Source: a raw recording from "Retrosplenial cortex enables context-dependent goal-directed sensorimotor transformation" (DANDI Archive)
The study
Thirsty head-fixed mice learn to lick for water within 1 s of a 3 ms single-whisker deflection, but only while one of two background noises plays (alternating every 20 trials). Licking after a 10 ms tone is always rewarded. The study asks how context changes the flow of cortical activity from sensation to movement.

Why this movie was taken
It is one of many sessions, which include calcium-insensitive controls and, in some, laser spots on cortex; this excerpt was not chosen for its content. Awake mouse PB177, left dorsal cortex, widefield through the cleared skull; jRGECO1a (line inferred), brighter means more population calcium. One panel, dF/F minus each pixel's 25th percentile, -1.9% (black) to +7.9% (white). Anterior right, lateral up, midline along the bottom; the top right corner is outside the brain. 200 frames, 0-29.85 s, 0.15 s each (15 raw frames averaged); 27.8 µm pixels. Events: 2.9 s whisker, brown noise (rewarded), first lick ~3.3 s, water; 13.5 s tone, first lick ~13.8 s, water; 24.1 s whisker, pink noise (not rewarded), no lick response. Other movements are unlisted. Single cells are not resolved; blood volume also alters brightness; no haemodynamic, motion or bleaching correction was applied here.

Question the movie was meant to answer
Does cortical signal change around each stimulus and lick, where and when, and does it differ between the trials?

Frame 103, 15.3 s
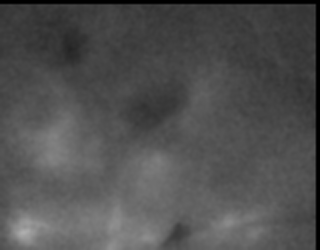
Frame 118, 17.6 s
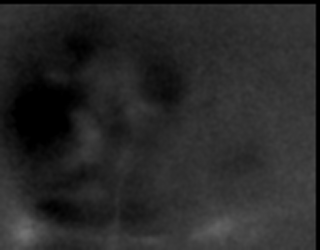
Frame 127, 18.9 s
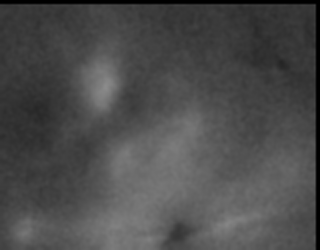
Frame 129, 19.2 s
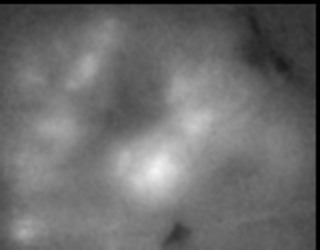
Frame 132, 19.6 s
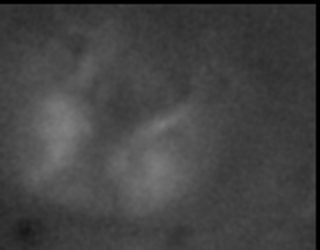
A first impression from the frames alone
An unprompted lateral whisker-territory flare precedes a lick-like cortical sequence. Seen: with no listed stimulus, a patch lights up almost alone at 18.6-18.9 s, close to the barrel and secondary whisker foci of 3.0 s. By 19.2 s limb, tongue-jaw and frontal areas are strong, an order resembling the rewarded whisker trial (focus at 3.0 s, broad spread at 3.1 s). Established: artificial excitation of barrel cortex can evoke licking in mice trained on whisker detection. Inference: spontaneous or self-touch activity here may have acted as a 'phantom touch' that released a false-alarm lick or a movement. Early whisking that simply leads a body movement is the main alternative, and this is one event.

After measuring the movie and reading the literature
Whisker-area flare before an unprompted burst of activity
Once, with no listed stimulus, a spot between two whisker areas lit up about 0.2 s before a burst over limb and mouth areas that resembled the response to a rewarded whisker touch, but similar flares usually led to nothing (2 of 12 were followed by a burst) and no lick or movement record shows what the mouse did.

What cannot be settled comes first: no whisker, jaw or lick trace covers 18-20 s in the files opened, so the cause and even the behaviour are untested. What follows is one event in one of five calcium movies.

The observation holds. At 18.6-18.9 s, with no listed stimulus, a compact patch brightens between primary and secondary whisker cortex; by 19.05-19.2 s limb, tongue-jaw and frontal cortex follow. Its contrast over a surrounding ring, 1.96%, is the largest in the clip, by a measure centred on the event; the tdTomato control never exceeds 0.40%. It reaches half its rise about 0.2 s before limb and jaw. It does not lead everything: at 18.75 s it stands at 56% of its rise, whisker motor cortex at 60%, retrosplenial at 49%, limb and jaw at 8-9%. And it lies 0.76 mm, mostly lateral, from the trained-whisker focus.

The later map resembles this movie's rewarded whisker trial (r = 0.89-0.93; 0.86 without limb). But against the same mouse's whisker-lick trial in another movie it gives only 0.75, less than the flare-less 11.1 s burst at 0.86. The limb/jaw ratio at its peak equals that of lick trials, though jaw activity fades faster. These maps cannot decide between a lick and another movement.

Is the flare a trigger? Counting with the fixed patch measure, 2 of 12 unprompted flares were followed by a broad rise, and 2 of 15 unprompted onsets had a flare before them, the discovery event being one of each. In the same mouse an equal flare at 14.1 s led to almost nothing. A looser regional test gave 5 of 15 onsets against 2.0 expected, but weakens to 3 of 13 (p = 0.23 by count, 0.05 by mean) without this event and a post-reward onset.

A background-noise switch is an unlikely cause: the paper reports rapid auditory activation at switches, and auditory cortex was quiet. Averaging to 0.15 s cannot make the patch but hides finer order.

I favour a spontaneous whisking or body movement (about 55%, inferred; PMC13326863), then an unlisted lick (about 27%). The nearest known result is PMC8788860: S2-projecting barrel neurons rise hundreds of milliseconds before false-alarm licks; PMC4915810 agrees. What is left as new is only a cortex-wide order in one event. Phantom touch gets about 4%. In the passages I read, the source does not align imaging to spontaneous movements.

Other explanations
1. Unlisted spontaneous lick with whisker-cortex activity before it (about 27%). For: 0.86-0.93 match in this movie, limb/jaw ratio and tongue-jaw focus like the tone lick; S2-projecting wS1 neurons rise before spontaneous licks (PMC8788860, PMC4915810). A lick at 19.2 s is allowed, since only a 2-5 s no-lick window precedes the 24.1 s trial. Against: jaw signal is short; match to the other lick trial of this mouse is only 0.75; licking is rare in no-stimulus trials (4-13%).
2. Phantom touch: the flare itself releases a lick (about 4%). Needs order, right column, lick, and sufficiency. Order held for limb and jaw only; column came out against (0.76 mm off); lick untestable; sufficiency came out against (2 of 12 flares followed by a burst); the 11.1 s burst had no flare.
3. Self-touch or contact of other whiskers (about 5%): fits the lateral position; untestable.
4. Flare and later burst coincidental (about 6%). Exploratory box test: 5 of 15 unprompted onsets had raised lateral activity before, against 2.0 by shift (p = 0.029 by count, 0.010 by mean). Without the discovery event 4 of 14 against 1.8 (p = 0.093, 0.022); also without the 6.0 s onset 3 of 13 (p = 0.229, 0.052). Control boxes elsewhere: p 0.15-0.54 by count, 0.16-0.86 by mean. So no firm general lead. The same box found 4 of 9 prompted onsets, of mixed modality.
5. Background-noise switch (<2%). It occurred at an unlisted time between 2.9 and 24.1 s; the paper reports rapid auditory activation at switches. Auditory signal at 18.6-18.9 s is -0.13 to 0.74%, against 5-6% after the tone; tone-map correlation at 18.45-18.9 s is -0.43 to 0.04.
6. Blood, motion or display artefact (<2%): too fast and focal, absent from the control.

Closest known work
Nearest: PMC8788860 (opened), two-photon imaging in a whisker/tone licking task; S2-projecting wS1 neurons rise hundreds of ms before false-alarm licks. Same: whisker cortex active before unprompted action in trained mice. Differs: single cells, known licks, averages. Left as new: only the cortex-wide order in one unprompted event whose behaviour is unknown.
PMC4915810 (opened): S2-projecting S1 neurons depolarise about 260 ms before spontaneous spout contact in trained, not naive, mice; differs in being whole-cell with known licks.
PMC13326863 (opened): brief spontaneous whisking with body twitches and pupil dilation; auditory cortex, supports the movement rival.
PMC9671502 (opened): widefield activity, limb cortex most informative, predicts self-initiated pulls; licks and paw movements similar. No focal whisker flare.
PMC4850419 (opened): inhibiting PV cells in S1 raises hits without raising false alarms; modest evidence against S1 disinhibition alone releasing licks.
PMC13313688 (source, passages read): no matching result found.
Search only, not opened: PMC7026117, PMC5174115.

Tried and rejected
Artefact, blood and gross motion. Noise-switch trigger. Same-column account. 'Patch first of all areas': whisker-motor and retrosplenial cortex rise with it. 'Limb-dominated burst' as a sign against licking: dropped, peak ratio equals lick trials. Flare as sufficient (2 of 12) or necessary (2 of 15). General lateral lead: not firm once the discovery event and the 6.0 s onset are removed. A focal-blob count across movies was not usable for rates: 566 blobs in the control, though none in the whisker territory.

